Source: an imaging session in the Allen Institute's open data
# A motor cortex neuron joins the crowd when the price of water rises

A mouse was asked to earn water with a single neuron in its motor cortex. Judged by its score, it got worse. It won its first trials in about a second, later needed about five, and missed the last five altogether. The experimenter's note reads "not great learning".

The cells tell a different story. The first rewards hardly involved the chosen neuron. They were won by a surge of activity that lit the whole patch of cortex, including the tissue around that cell. Over the next few minutes, moving the water came to cost about eight times more signal. The surge grew no bigger, but the chosen neuron began to fire inside it, and gained more there than any other clearly active cell. Meanwhile, surges stopped coming promptly at the start of each trial, which accounts for most of the slowing. During the closing run of misses, a small group of cells that had been almost silent throughout the work came on.

## The circuit and the experiment

Layer 2/3 of motor cortex is a sheet of excitatory pyramidal cells interwoven with inhibitory interneurons. It combines input from the thalamus and other cortical areas and drives the deeper cells that send commands out of cortex. In a brain-computer interface, the experimenter decides which cell matters, and the brain has to discover that cell from the consequences of its firing.

Here, excitatory cells 150 µm deep in primary motor cortex carried the calcium indicator jGCaMP8s and were imaged 58 times a second. The mouse was a six-month-old male in its eighth session. After a tone, fluorescence from one "conditioned neuron" stepped a water port towards the mouth, with a lag of about 0.4 s. The port had ten seconds to arrive. The mouse won 80 of 93 trials in 15 minutes. In the published protocol, a new cell is chosen each day for being active but responding weakly at the start of trials (Daie and colleagues, bioRxiv preprint, 2026, PMC12991118).

About four minutes of rest were recorded on either side of the task. Before and after all of this, a laser stimulated 100 sites one at a time, through the light-gated channel ChRmine, to probe local connections.

The account rests on 155 clearly active cells, some of which may be dendrites, and on the neuropil, the mesh of axons and dendrites between them. Cell activity has the neuropil's glow subtracted and is given in standard deviations (SD) of each cell's own signal. All measurements come from this one session, and no record of body movement was available.

## 1. Rewards ride on surges of the whole field

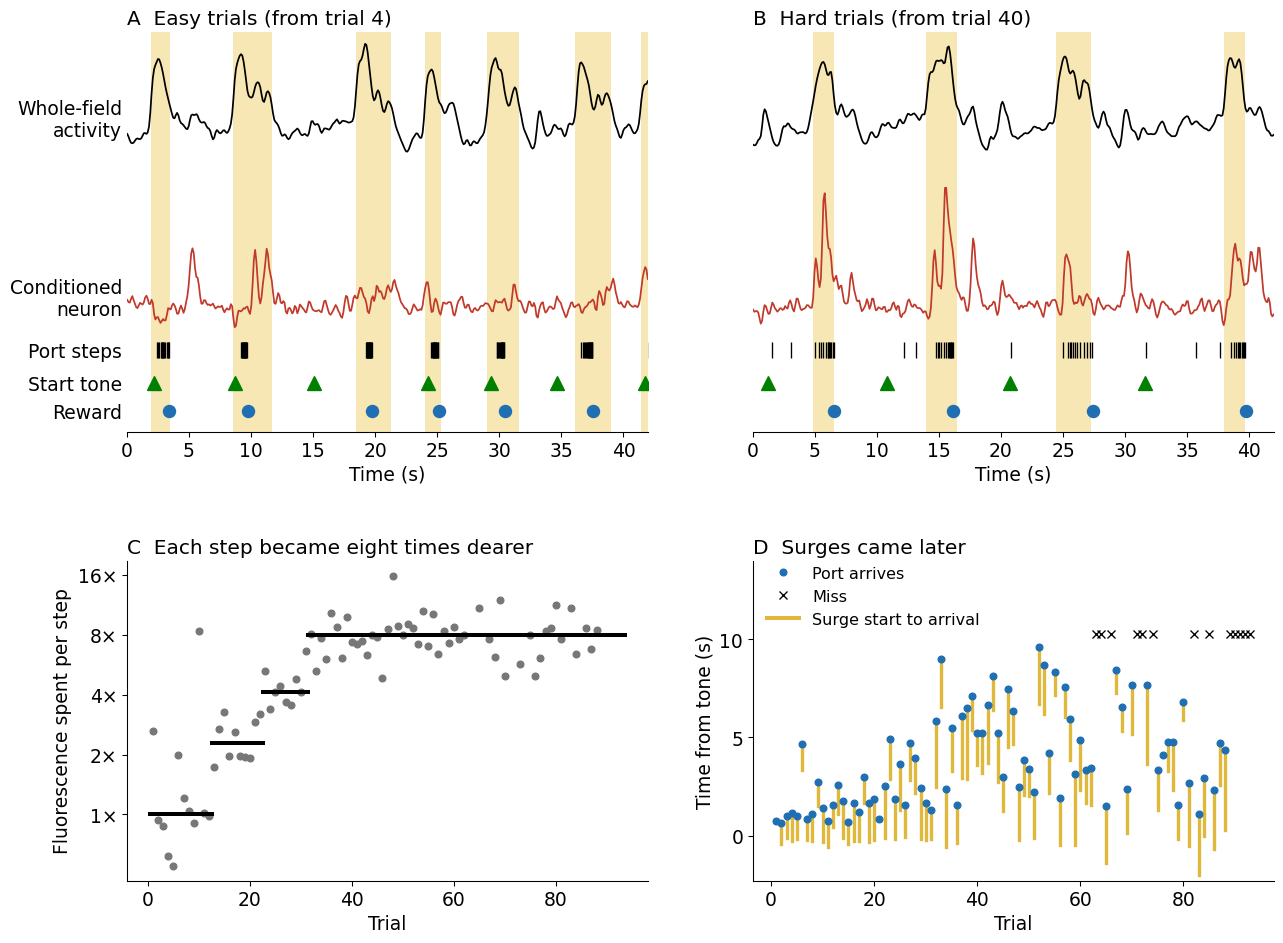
About seven times a minute during the task, the neuropil brightened abruptly across the entire field, and the cells rose with it (panels A and B, shaded). A surge that won water lasted a median of 2.3 s and typically ended at the reward. Of the 80 rewarded arrivals of the port, 78 had a surge in the preceding 1.5 s, against 32 expected if the timing were unrelated. Surges filled 36% of the time in which the port could move, yet accounted for 81% of its steps.

At first the surge was all that was needed. Ten of the first twelve rewards came without any detectable burst in the conditioned neuron. The interface read the light coming from that cell's location, and on a typical trial the brightening of the surrounding neuropil explained essentially all of the rise that moved the port.

Then the exchange rate changed. The fluorescence needed for one step climbed about eightfold, apparently in three stages near trials 13, 23 and 32 (panel C). These changes are inferred from how the port moved; presumably the experimenter was tightening the task. At the final price, the neuropil explained only 27% of the signal, and 41 of 49 rewards were preceded by a real burst in the cell.

The surge is probably the cortical side of a body movement. Movement-related activity is widespread in the mouse brain and strongest in motor regions (Nature Neuroscience, 2025, PMC12779545). A simple shift of focus is a poor explanation, because every sampled patch of neuropil brightened, whereas bright inactive structures showed no consistent change in direction. My guess is that the mouse arrived with a habitual action that had paid in earlier sessions.

## 2. The conditioned neuron is drawn into the surge

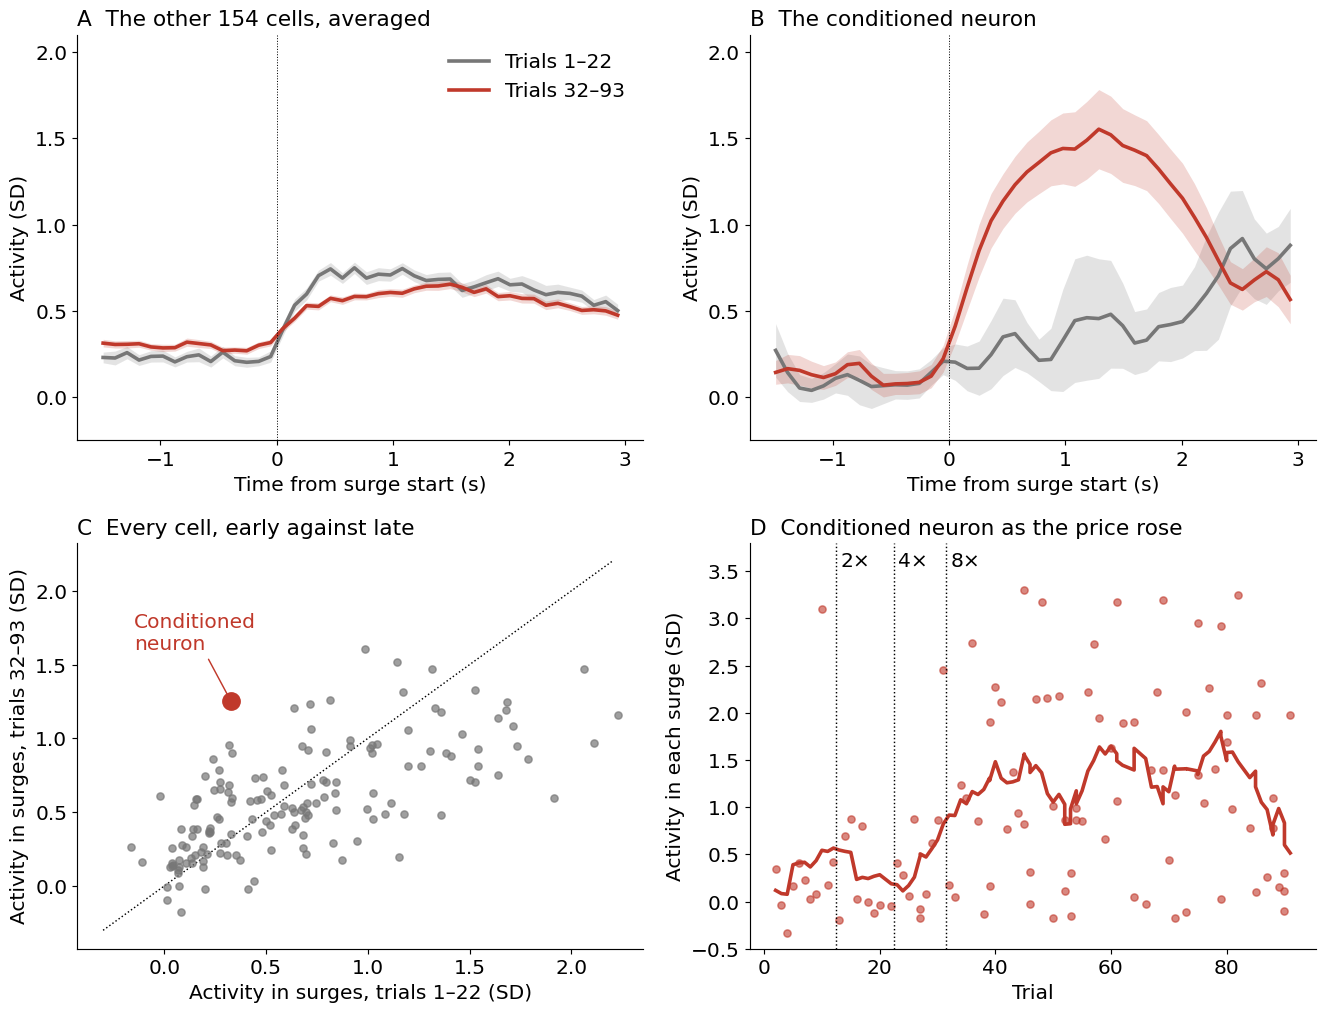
In trials 1–22, the conditioned neuron was a minor participant, averaging 0.33 SD over the first two seconds of a surge. From trial 32 onward it averaged 1.25 SD (panel B; p < 0.001). That was the largest gain among the 155 cells (panel C), though one dim cell outside that set matched it. The other cells fell slightly on average, from 0.66 to 0.58 SD, and the neuropil surge itself did not grow. The population was not frozen: nine other cells gained significantly and fourteen lost.

The change came between about trials 28 and 36, some four minutes into the task and close to the last price rise (panel D). It was incomplete: the neuron burst in a fifth of early surges and about two thirds of late ones. It joined as a follower. Its first burst in a winning surge peaked a median of 0.9 s after the surge began, so it is unlikely to have ignited the event.

Several duller explanations fail. A harder task rewards only large bursts, which could fake an improvement, but these figures count every surge, rewarded or not. A weak responder has room to rise, but other cells that started equally low gained only about 0.1 SD. Longer surges cannot be the cause, because the gain was already present in the first second. The sight or touch of the moving port is an unlikely driver, since the port moved fastest in the early trials, when the cell was quiet. Without any correction for neuropil or drift, the cell's gain stayed among the largest.

The gain did not spread to its neighbourhood. The twelve nearest active cells lost 0.13 SD on average. Cells that had fluctuated with the conditioned neuron during the earlier rest did tend to gain more (rank correlation 0.25), which hints that shared input mattered more than proximity.

Across ten mice, Daie and colleagues also found sparse changes that favoured the conditioned neuron, though there nearby cells tended to share in them. This session shows that such a change can hide beneath a worsening score. It cannot show that the price rise caused the change, because price and practice increased together.

## 3. The neuron changes partners without bursting more often

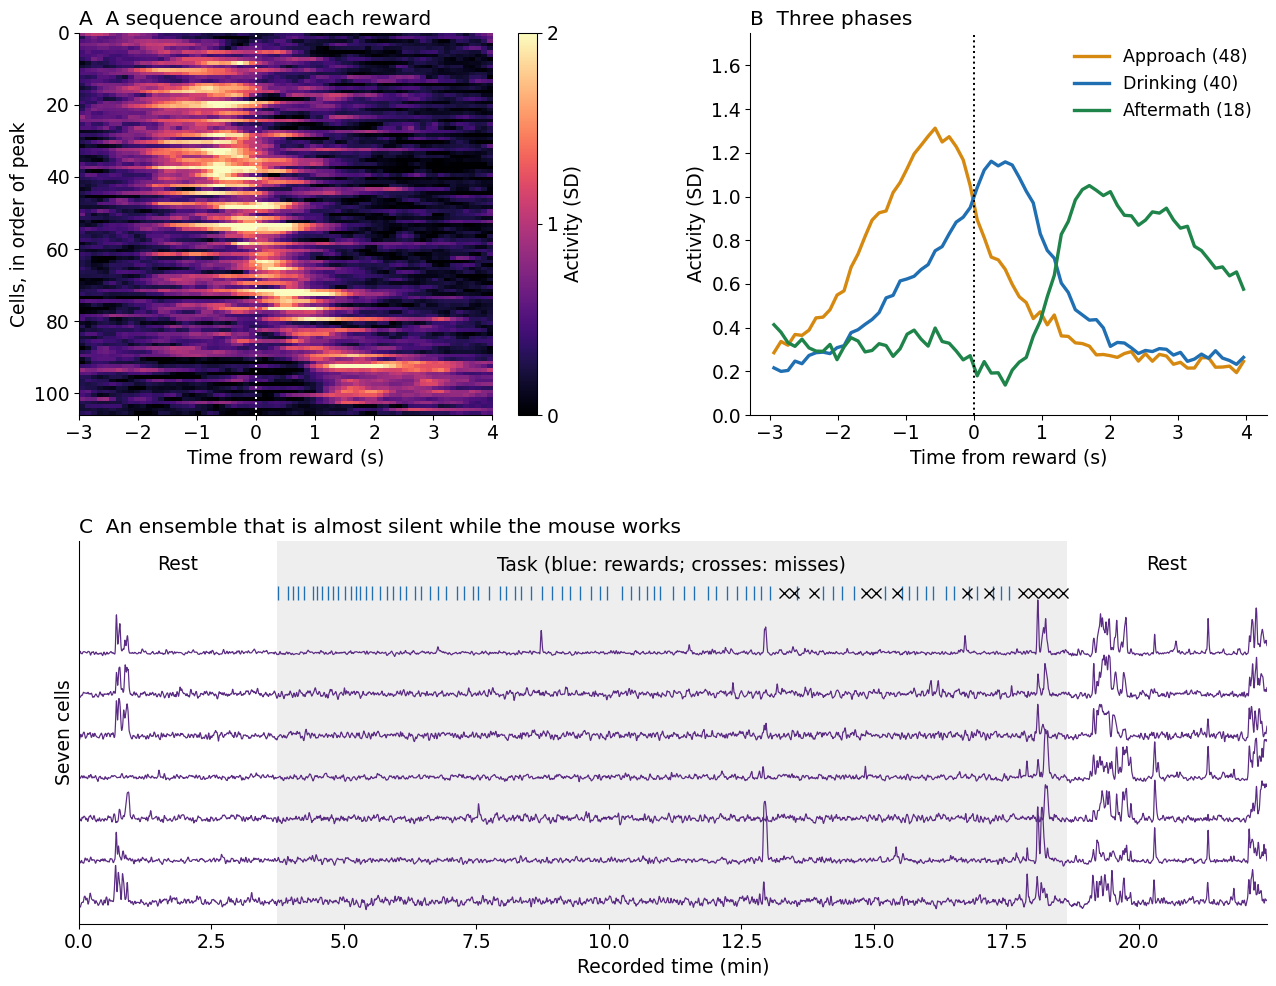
Activity around each reward unfolded in a sequence. Of the 155 cells, 106 (68%) were reliably timed to reward, and their order held between alternate trials (rank correlation 0.79; panel A shows trials not used for sorting). The sequence is continuous but divides usefully into three phases (panel B). Forty-eight approach cells peaked before the reward, 40 drinking cells peaked during the roughly one second of licking, and 18 aftermath cells peaked later.

The aftermath cells dipped during drinking and then rose steeply, reaching half height 1.2 s after reward. They might seem to signal that licking has stopped, but their timing was the same after bouts averaging 0.7 s and 1.5 s. They follow the reward at a fixed delay, perhaps tracking swallowing or a return to a resting posture.

The conditioned neuron began the task in this late company. Over the first 31 trials its activity correlated with the aftermath cells (0.32) and hardly at all with the approach cells (0.07). For the remaining trials the preference reversed, to 0.17 and 0.48. Firing after the reward was worse than useless. The next trial waits for the cell to fall quiet, and more activity after a reward meant a longer wait (rank correlation 0.59).

Its overall output barely changed across this switch. It burst 7.7 times a minute in the first 31 trials and 7.2 afterwards, both nearly three times its earlier resting rate, with bursts of nearly the same size. But the share of bursts that fell in surges, away from the period after reward, rose from 30% to 62%. The old habit was diluted more than erased: the cell still gave 0.4 bursts after each reward, against 0.55 before, while rewards became rarer.

Two mechanisms could do this. Synapses from approach cells onto the neuron may have strengthened; Daie and colleagues found that local connections do change with this kind of learning. Or the mouse may have altered its movement so as to engage an input the neuron already had. The second is plausible, because at rest before the task the cell already correlated with both groups, at about 0.3 each.

## 4. Surges come loose from the start of the trial

If the neuron improved, why did the mouse slow down? The median time to bring in the port grew from 1.0 s in the first twelve trials to 4.8 s at the final price. Only about one second of that increase arose within the winning surge, whose run from onset to arrival lengthened from 1.3 to 2.3 s. Most was spent waiting for that surge to begin (first figure, panel D).

Early surges were tied to the start of the trial. They began about a quarter of a second before the tone, so the tone is an unlikely trigger. A likelier one is the withdrawal of the port, which in this protocol just precedes it. Such a surge opened 16 of the first 22 trials but only 21 of the last 62 (p = 0.002). The field now often lay quiet for several seconds and then surged with no evident cue. Surges became only about 15% rarer; what they mainly lost was their timing. The link loosened around the last price rise and then got no worse: at the full price, a third of trials opened on a surge both before and after the misses began.

The first 62 trials were all won, including 31 at the full price. The 13 misses were of two main kinds. Seven had no surge in the body of the trial. In five of the other six, the field surged but the conditioned neuron did not burst. In the last five trials the resting glow at the cell also dimmed by 8%, which would have slowed the port further.

Launching a surge and routing it through the right cell therefore look like separate problems. Routing improved but stayed unreliable, while launching became less prompt. My guess is that launching depends on motivation, set outside this patch of cortex, which waned as the effort rose. Fading thirst may have added to the later misses.

## 5. Resting surges use a different mixture of cells

The field also surged with no task, 3.8 times a minute before it and 2.4 times a minute after, although by then the image had lost about an eighth of its contrast. These events were shorter than winning surges (1.4 s) and about 70% as high.

They were not simply small copies. The pattern of participating cells was repeatable among winning surges (correlation 0.92 between halves) and among resting surges (0.78), but the two patterns correlated at only 0.35, or about 0.5 counting only each cell's rise. Approach cells were less active at rest (0.61 against 0.98 SD), although surge size explains over half of that gap. Aftermath cells, which stayed near baseline at the start of a winning surge, joined in at rest (0.56 against 0.32 SD). The task thus separates in time cells that otherwise fire together, as would be expected if one practised action replaced assorted fidgets.

Little of the conditioned neuron's change clearly outlasted the task. It burst 2.7 times a minute at rest beforehand and 1.9 times afterwards, and its balance between approach and aftermath partners was again about even. It did respond more in resting surges after the task (0.73 against 0.26 SD). That comparison rests on only 22 surges and vanishes without correction for neuropil and drift, so it is a hint at most.

## 6. Seven cells share rare episodes, mostly outside the work

The most unusual cells had almost nothing to do with reward (third figure, panel C). Seven cells, scattered over more than thirty cell-body widths, switched on together in eight episodes lasting from 1 to 44 s. Their average pairwise correlation was 0.48, against 0.04 for the population. They ignored the task's surges.

Their episodes occupied 7% of the first rest and just 0.6% of the 14 minutes in which the mouse was earning water. That share came from a single five-second episode, two trials before the first miss. Episodes then filled 24% of the closing run of five misses, nearly all in one bout, and 30% of the final rest. No episode accompanied the eight earlier misses or most of the resting time, so the cells do not simply signal failure or idleness. Much the same population pattern appeared in episodes before and after the task (correlation 0.76, or 0.70 without the seven), so they are the core of a wider group.

The neuropil around these cells stayed flat while they brightened, and each had its own time course within an episode, with some sitting out. Both facts argue against contamination or a jolt of the brain. Something specific drives them, and it is not general excitement, since whole-field activity was no higher than during ordinary rest.

My guess is grooming, or a similar bout of forelimb and face movement. During two of the three episodes within the task, the lick sensor registered stray contacts, in one case when the port had not yet arrived. Whatever the behaviour is, a recording confined to successful trials would have nearly missed these cells.

## 7. Driving one spot faintly suppresses its surroundings

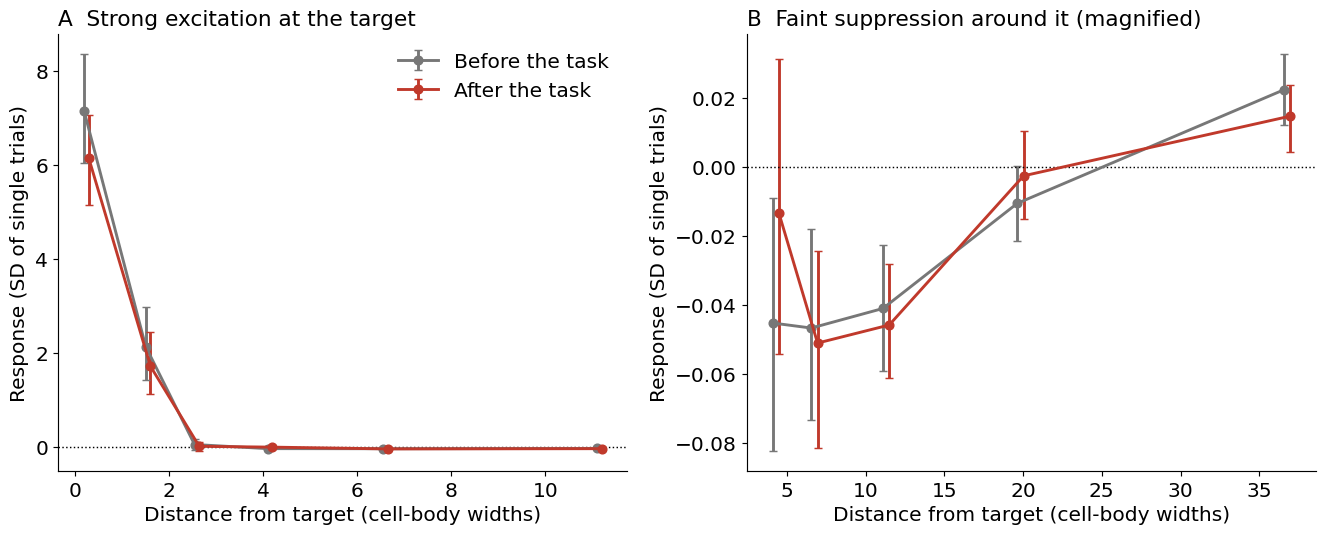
Detector dropouts spoiled about 40% of the light trials. In the rest, a 92 ms stimulus reliably excited the target at 77 of the 88 sites with enough repeats. Active cells at the target responded by 6.7 times their trial-to-trial variability (panel A). Of 62 cases in which another cell lay within two cell-body widths, 24 responded too, probably to the light itself. Each stimulus therefore drove one cell or a very small cluster in the imaged plane.

Farther out the sign reversed. Cells 3 to 14 widths away were less active than when the target was remote, by 0.06 of their trial-to-trial variability (panel B; p < 0.001 against shuffled target positions). That is about 1% of the direct response. The neuropil dimmed too, but the dip in the cells survived its subtraction, and was similar before and after the task (0.065 and 0.058).

The probable route is through interneurons: the driven cells excite inhibitory neighbours, which damp the surrounding pyramidal cells. Similar suppressive surrounds occur in auditory and parietal cortex (Khoury, Ferrone and Runyan, Journal of Neuroscience, 2025, PMC11905346).

Individual connections were too weak to resolve. Only 16 of 11,718 pairs at least three widths apart passed a test that about 12 would pass by chance. The conditioned neuron's average response to distant sites was near zero both before and after the task. With roughly a dozen repeats per site in each block, that neither supports nor excludes a change in its synapses.

The light drove many cells harder than they usually fire. Of 48 strongly driven targets, 28 produced five or fewer natural events as large as their light response in 22 minutes of rest and work, although most showed smaller ones. About half of the driven targets fired too sparsely to count as clearly active, so the fractions given above describe the busier cells of this tissue.

## What the session suggests

No single spot, driven alone, came close to setting off a surge, and its net effect on its surroundings was slightly inhibitory. A surge therefore seems to need many cells driven together, whether from within this patch or from elsewhere. The mouse appears to have controlled its neuron in two stages: it launched a broad pattern of motor cortex activity, and within minutes more of that pattern reached one cell. Whether the change lay in local synapses or in the movement itself remains open. The second stage improved while the first lost its timing and the price rose, and the score showed only the decline.

